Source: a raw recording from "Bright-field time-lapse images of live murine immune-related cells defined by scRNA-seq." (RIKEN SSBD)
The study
The depositors filmed single live mouse cells without labels, then isolated each with an automated cell picker and assigned its type by single-cell RNA sequencing. One set covers three cell lines (T cell, leukemia, hematopoietic progenitor); the other covers primary peripheral blood mononuclear cells (CD4+ T, CD8+ T and B cells).

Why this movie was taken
It is one of many recordings in a collection pairing live-cell images with sequencing-defined type, and was not chosen for any event. It shows one primary B cell; any other cell in view would be of unknown type. No treatment, stimulus or control is recorded; medium, temperature and substrate are unknown. Greyscale transmitted light, Nikon Ti2-E, 20x objective, one focal plane; brightness is optical contrast that depends on focus, not a reporter. There are 30 frames, 1 min apart, 0 to 29 min. The field is 32 x 32 µm, enlarged 4x (0.08 µm per pixel as shown; original sampling 0.32 µm), with fixed contrast and no frame averaging. The crop appears re-centred on the cell in each frame (inferred), so travel across the dish cannot be read.

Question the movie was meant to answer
What do the outline, size, internal texture and optical contrast of this B cell look like over 29 min, and do they change?

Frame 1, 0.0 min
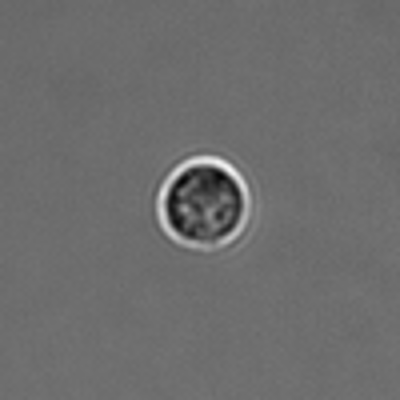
This is a single primary mouse B cell, probably a resting one. In such lymphocytes a nucleus full of condensed chromatin fills most of the cell, leaving a thin rim of cytoplasm with a few mitochondria and small vesicles. Beneath the membrane, an actin cortex under myosin tension, opposed by internal pressure, keeps an unattached cell round. From other work, circulating B cells idle in this form until chemokine or adhesive cues make them polarise and crawl, or antigen makes them spread and, over many hours, enlarge. With no stimulus recorded, the movie asks how steady the unprompted shape and interior are over half an hour.

At the start the cell is compact and nearly circular, about 6 to 7 µm across, small enough to suit a non-activated lymphocyte. It shows no leading edge, uropod or spread lamella, so its cortex is evidently balanced almost all the way round; one slight irregularity at the lower margin could be a tiny protrusion or membrane fold. The continuous, sharp border and dark, refractile body suggest an intact cell, though viability is not tested. The interior mottling probably combines chromatin clumps with overlying organelles, which one unlabelled focal plane cannot separate.

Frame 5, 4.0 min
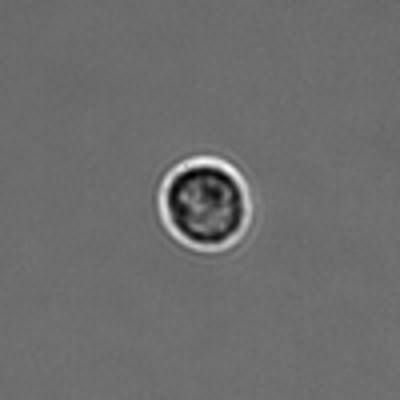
The B cell holds its resting, unpolarised form on one spot while it turns slightly as a whole. Against the faint fixed background it strays no more than about 1 µm, too little for an unattached cell over minutes, so a weak contact probably holds it. Its diameter is unchanged and no front or uropod forms, so cortical tension still balances internal pressure. The irregularity at the lower margin is gone by 1 min. The outline becomes faintly angular at 2 min and slightly oval by 4 min, and a tiny notch in the upper left border at 2 and 4 min could be a membrane fold or adhering thread.

The interior has no clear match from 0 to 2 min. From 2 to 4 min, however, the mottling and the shallow facets turn clockwise together, by roughly 25 to 35° and then 10°, and the dark patch near the centre at 2 min lies off-centre at 3 and 4 min. Condensed chromatin generally keeps its arrangement over minutes, so turning of the whole cell explains part of the change. Out-of-plane rolling, organelle movement or focus could account for the rest.

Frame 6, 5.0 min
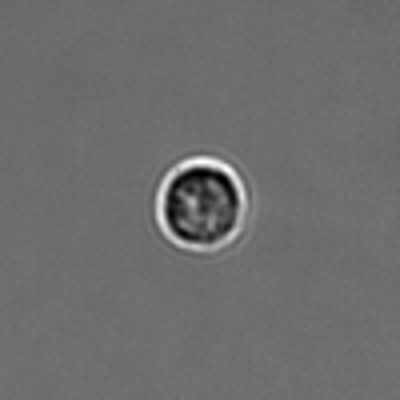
The B cell stays round and unpolarised while its interior changes again and one stretch of its edge loses curvature. It has not moved from its spot and its diameter is unchanged, so there is no sign of crawling, swelling or spreading. The lower right margin is now slightly flattened, with shallow corners at either end and a fainter rim between them. This could be a brief local imbalance in cortical tension, a membrane fold, or a small tilt of the cell. It is only one frame old and no larger than the earlier shape changes, so it is not yet a sign of polarisation. The tiny notch in the upper left border is still there.

Inside, the large dark patch seen at 4 min is no longer distinct. A smaller dark spot now lies on the opposite side of the upper half, beside a bright oblique streak. A further small clockwise turn of 10 to 15° recovers part of the pattern, but does not account for these new features or for the flattened edge. Some out-of-plane rolling, nuclear turning or organelle movement is therefore likely as well, with focus drift still possible.

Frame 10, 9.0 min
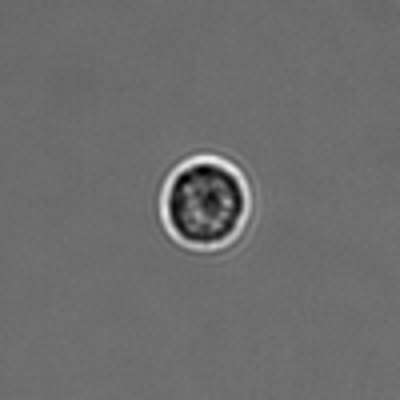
The B cell rocks on its spot and keeps its near-round form, with shallow facets that partly turn with it and partly reshape. The flattening at the lower right has rounded out by 6 min, which rules out the start of lasting polarisation there. Shallow corners then appear elsewhere, including a blunt apex at the top at 7 min. By 8 min the outline and the mottling have both turned about 40° clockwise, so these facets belong to a slightly irregular cell turning as one body and were not newly made. By 9 min the cell is slightly oval, a change that turning in the image plane does not explain; out-of-plane tilt or uneven cortical tension would. Size is unchanged. In other cells cortical actin turns over within tens of seconds to a minute, fast enough to reshape such dents.

From 8 to 9 min the mottling turns back by about 40° without the outline following it, so the nucleus may turn somewhat independently of the surface. The dark patch right of centre at 8 min is probably the one nearer the centre at 9 min, now surrounded by small bright grains. It could be clumped chromatin and the grains organelles or gaps between clumps, though rolling or a focus shift could add to the change.

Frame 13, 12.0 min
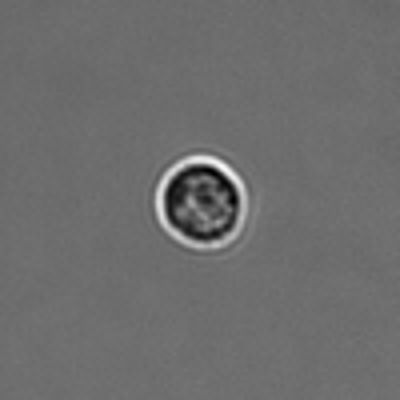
The B cell turns anticlockwise on its spot, carrying its contents and much of its slightly uneven outline with it, still without setting up a front and rear. The slight oval of 9 min is nearly gone at 10 min. By 12 min the upper right and lower left margins are both somewhat flattened, leaving the cell slightly elongated between them. Some of this outline is carried round from the previous frame, but the elongation also deepens, so uneven cortical tension or out-of-plane tilt probably adds to it. Size is steady and neither end extends a lamella or narrows into a uropod, so this is not polarisation.

Inside, the dark area right of the centre at 9 and 10 min lies just above it at 11 and 12 min, while the bright grains around it form an oblique streak by 12 min. A turn of about 20°, then 40°, then 10° brings the mottling of each frame well onto the next, so this is probably one structure, perhaps a chromatin clump. Continuous large-angle rolling out of the image plane is therefore unlikely over these minutes. The facets turn nearly in step, which favours rocking of the whole cell about a loose contact over nuclear turning alone.

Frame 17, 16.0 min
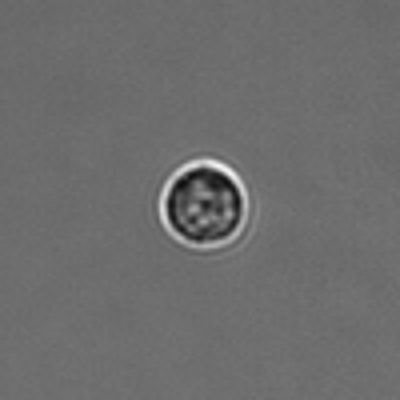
The B cell rounds up again, so the paired flattening of 12 min was another passing shape and not the start of a lasting axis. It still sits on the same spot. At 13 min its long axis and its mottling have both swung back clockwise by about 45°, leaving an upright oval that is nearly gone by 14 min, so this step was mainly the cell turning. By 16 min the body is almost circular apart from a tiny point at the top, which could be a small membrane fold or a local bulge; it is one frame old and near the resolution limit. At 15 and 16 min the lower border is weaker and the cell looks about 2% smaller at its bright margin, and a slight tilt or focus change would suffice for that.

Inside, the central dark area splits into two spots at 13 min, becomes a narrow bar at 14 min and has no clear successor at 15 min. The mottling cannot be matched securely across 13 to 15 min, so the cell may then have rolled out of the plane. A compact spot appears at the centre at 16 min, when the pattern again matches the previous frame after a clockwise turn of about 35°. Nuclear turning and organelle movement remain possible.

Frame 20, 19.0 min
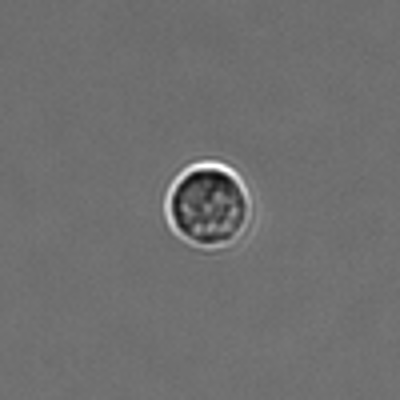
The B cell loses its place on the dish: after about 17 min within 1 µm of one spot, it is carried roughly 8 µm between 17 and 18 min and 14 µm more by 19 min, measured against the faint fixed background. It forms no front or uropod as it goes, so a weak contact has probably let go and fluid flow or settling now moves the cell passively. Crawling would need a polarised shape; movement of the dish or stage is not excluded.

The outline still shows only shallow facets. The top and the lower left margin are flattened at 17 min, the top is bluntly angled at 18 min, and by 19 min the cell is rounder. Apices have appeared at the top at 7, 16 and 18 min, but the cell turned by tens of degrees in between, so they need not be one site.

The mottling barely changes from 16 to 17 min, although the central spot fades, then cannot be matched once travel begins, as expected if the cell rolls. By 19 min a bright grain lies at the centre and three more line the lower margin; they could be mitochondria, vesicles or gaps between chromatin clumps. The cell looks up to 5% smaller at its bright margin than early on and its right and lower border fades, so tilt or focus has probably changed; shrinkage is not shown.

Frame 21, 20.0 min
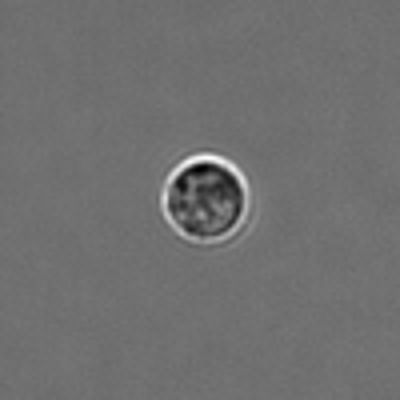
The B cell keeps its rounded, resting form while it is carried a further 9 µm on the same heading, so it travels without the polarity that crawling needs. The straightened upper right flank has curved out again, leaving the body nearly circular with at most a slight flattening at the upper left. Like the earlier facets, this fits a cortex that evens out its tension, or a slightly uneven cell turning in profile. Its diameter stays within the earlier variation, and no front or uropod appears.

Inside, the row of three grains along the lower margin is lost, and two bright grains now lie at the lower left and below centre. Dark patches sit against the border at the top and upper left, where the margin was more evenly dark. These could be peripheral chromatin clumps brought into view as the cell rolls along. The grains do not shift together in one obvious direction, and no turn in the image plane brings the old pattern onto the new one, so the turning is probably out of plane; organelle movement or a focus change may also contribute.

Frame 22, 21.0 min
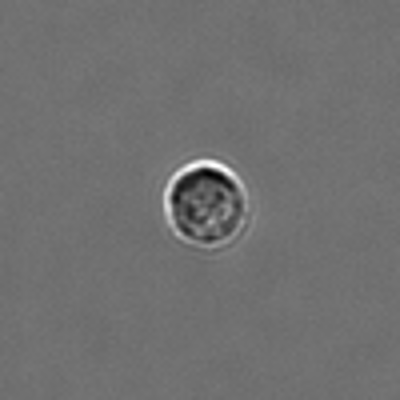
The B cell travels on, by about 14 µm in this minute, and breaks roundness slightly at its upper margin, where a blunt apex like those of 7, 16 and 18 min stands between two straightened flanks. Because the cell has turned and probably rolled between these frames, the recurrence does not point to one weak patch or fold. The bright margin fades on the right and below, and the body is a few percent narrower than early on, as a tilt or focus change would produce. The apex does not extend into a protrusion, so the cell has not polarised.

Inside, the separate dark patches at the top and upper left give way to a smooth dark crescent, and the mottling is confined to a rounded area below it. One possibility is an off-centre nucleus, with a thicker cap of cytoplasm above. However, the border is brightest beside the crescent and faint at the lower right, so tilt or a focus change could produce the same shading. A crescent lasting several frames would favour a real internal asymmetry.

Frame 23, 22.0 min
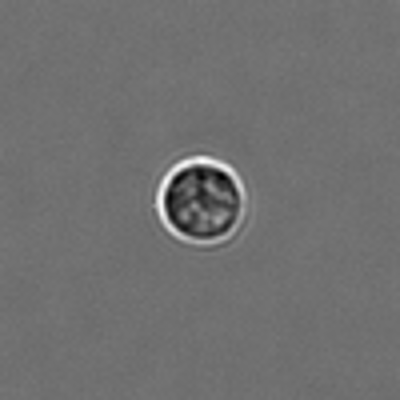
The B cell rounds up again while being carried another 12 µm, and the dark crescent under its upper margin is gone after one frame, which weakens my suggestion of an off-centre nucleus beneath a cap of cytoplasm. The narrowing has reversed and the apex is much shallower, leaving only a slightly straightened upper right flank. The cortex may have evened out its tension, though rolling as the cell travels could also restore a circular profile.

The mottling now reaches most of the way to the edge, with coarse dark branches meeting near the centre between paler areas. The branches could be linked chromatin clumps, but the border has also become more evenly bright, so a changed tilt or focal level may explain much of this, including the marginally wider outline.

A tiny point projects from the left margin. It could be the tip of a microvillus or a small membrane fold, since electron microscopy shows microvilli on B cells (PMC7516127), but an adhering particle would look the same. It is too small to indicate a leading edge.

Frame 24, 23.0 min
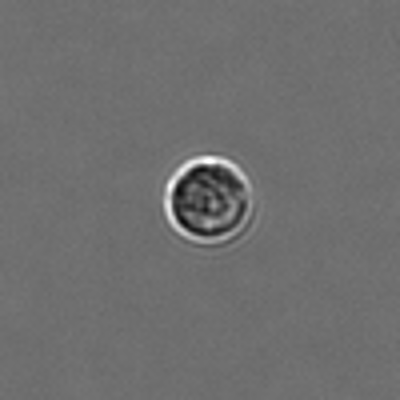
The B cell is carried another 14 µm and loses a little of its roundness again while its interior is reordered within the minute. Both upper flanks straighten, leaving a blunt top and a shallow corner on the upper right side, but diameter is essentially unchanged and no lamella or uropod forms, so the travel still looks passive. Uneven cortical tension or a slightly irregular cell rolling along would explain the shape. The tiny point on the left margin is gone, so it was a short-lived fold or microvillus, a loose particle, or a feature that rolled out of view.

The branching dark pattern gives way to a rounded mottled area, with a pale arc curving beneath it and up its right side. The mottled area could be the nucleus and the arc the cytoplasm around it, but the arc is one frame old. Where it reaches the right margin, the dark rim is interrupted and the border is faint. A vesicle or fold could lie there, though tilt or focus could also weaken the edge, so this is not evidence of a membrane break.

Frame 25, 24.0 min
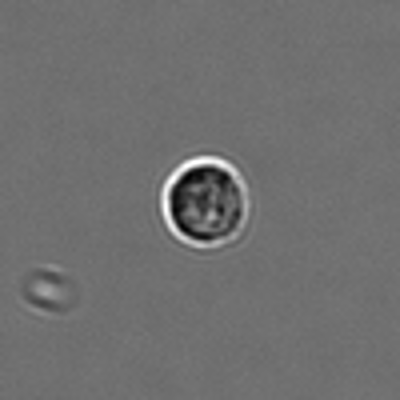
The B cell slows, moving about 7 µm, and appears as an upright oval, much as at 13 min, without committing to a front. It is a little taller and hardly wider, with a shallow dent at the lower right, which fits a brief imbalance in cortical tension or an uneven cell turning in profile. Neither end forms a lamella or uropod.

The pale arc of 23 min is lost, weakening my reading of it as cytoplasm around a nucleus. A dark spot now lies right of centre beside a bright grain, and the dark rim closes again on the right, though thinly. The gap there was therefore probably optical, or a passing fold or vesicle. Rolling, organelle movement or a focus change could have reordered the rest.

A small, pale, oval body about 4 µm long has entered the field, roughly 10 µm from the B cell. It could be a platelet, a tilted red cell or debris. It does not touch the cell. Had it been fixed to the background it would already have been in view at 23 min, and it was not, so it too is being carried along.

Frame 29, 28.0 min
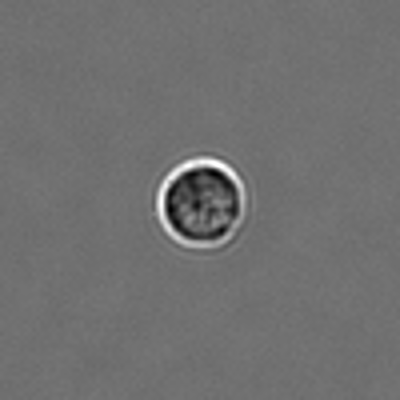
The B cell comes almost to rest and is then swept on: it moves 5 µm by 25 min, less than 1 µm by 26 min, under 4 µm by 27 min and about 16 µm in the last minute. Such stop-and-go travel without any front or uropod fits a cell that catches briefly on the surface and is released. The upright oval persists at 25 min in the same orientation, then gives way at 26 min to an angular outline with a flat lower left side. By 27 min only a blunt corner on the left remains, and by 28 min the cell is nearly circular. Size is steady.

The dark rim is interrupted on the right again at 25 min, with a tiny nick in the border. At 28 min a smaller nick lies at the lower right and a tiny point stands off the left margin, like that of 22 min. A real surface fold, microvillus or attached particle is therefore likelier than my 24 min note allowed, though these need not be one site.

Inside, pale bands at 26 min yield to discrete dark spots at 27 min. The one near the centre may persist at 28 min, but turning, organelle movement and focus remain inseparable. The small oval body is gone by 25 min and was not seen touching the cell.

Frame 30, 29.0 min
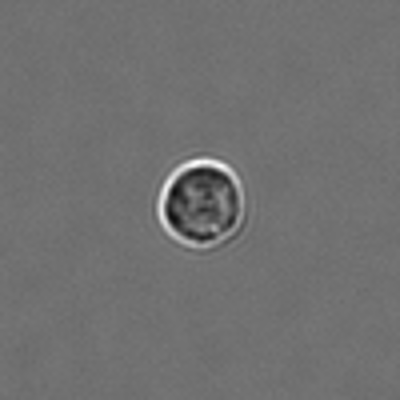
The B cell ends the half hour compact and unpolarised, but about 110 µm from where it sat for the first 17 min. It moves another 8 µm in this minute on much the same heading. Its upper left and lower right flanks straighten, making the outline slightly oblique, and no lamella or uropod forms. Uneven cortical tension or turning of an irregular cell remains the likely cause.

The nick at the lower right is no longer distinct. A bright grain now lies just inside the flattened margin nearby, where the dark rim is interrupted. It could be a vesicle or the same surface fold seen from another angle, but one frame cannot decide. The dark spot near the centre is lost, replaced by short dark bars at and above it, so its possible persistence from 27 min went no further.

Across 29 min the outline fluctuates without trend, while the cell looks about 3% smaller and thinner-bordered in the second half than in the first, probably because focus or tilt changed. The internal texture could often be followed from minute to minute while the cell stayed put and rarely once it travelled. That fits an idling lymphocyte first rocking on a loose contact and then rolling along passively, though organelle movement and focus drift were never excluded.

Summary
A resting B cell stays round because an actomyosin cortex under tension balances internal pressure around a compact, nucleus-filled body. This one, about 6 to 7 µm across, kept that unpolarised form for 29 min, and no lamella or uropod formed. Its behaviour fell into two phases. For 17 min it stayed within about 1 µm of one spot against the faint fixed background, rocking clockwise and anticlockwise by tens of degrees. Its mottling could be matched across many one-minute steps (2–5, 7–13 and 15–17 min), and its shallow facets sometimes turned with it (2–4, 7–8 and 9–12 min). From 17 to 29 min it was carried about 110 µm on a nearly straight path, at up to 16 µm per minute with a near stop at 25–26 min, and its interior could seldom be matched between frames.

A weak contact probably held the cell and then let go, after which flow rolled it along. Crawling is unlikely without polarity. Other round B cells in this collection travel on a similar heading with similar pauses, while a polarised CD8+ T cell wanders. Movement of the dish or stage is not excluded. The cell's type comes from sequencing; its resting state is inferred from size and shape.

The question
The movie answers partly. It describes appearance well: the B cell is compact, refractile and near-circular, with a mottled interior and an outline that departs from a circle only slightly, through turning and some real reshaping (ovals at 9, 13 and 24–25 min). Apparent size falls a little: the bright margin is about 6.8 µm across until 14 min and 6.5–6.7 µm from 15 min on, and the dark body loses 2–3%. The border also thins and weakens below from 15 min and on the right from 19 min. Since border and size change together, focus or tilt may explain both, and shrinkage is not shown. One focal plane cannot show whether contrast changes are biological. One cell cannot define B cells generally.

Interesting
1. The cell left its spot between 17 and 18 min. Confidence is high that it moved against the background and moderate that this was passive release. Tracking beads on the dish and in the medium would separate flow, stage movement and crawling.

2. Before release, contents and outline sometimes turned together (about 40° between 7 and 8 min), but between 8 and 9 min the contents turned alone. Confidence is high in the first and low that the nucleus turned independently. By my estimate, thermal motion alone could turn a free cell this size by tens of degrees a minute. Fast z-stacks with a DNA dye and a surface-bound bead would test this.

3. Small border marks came and went: a notch at the upper left at 2 and 4–6 min, nicks at 25 and 28 min, a point off the left margin at 22 and 28 min, and rim gaps at 23, 25 and 29 min. Folds, microvilli, an adhering thread or particles are possible; confidence is low that any is one site. Fast membrane-dye imaging would identify them, and a viability dye would exclude early damage.

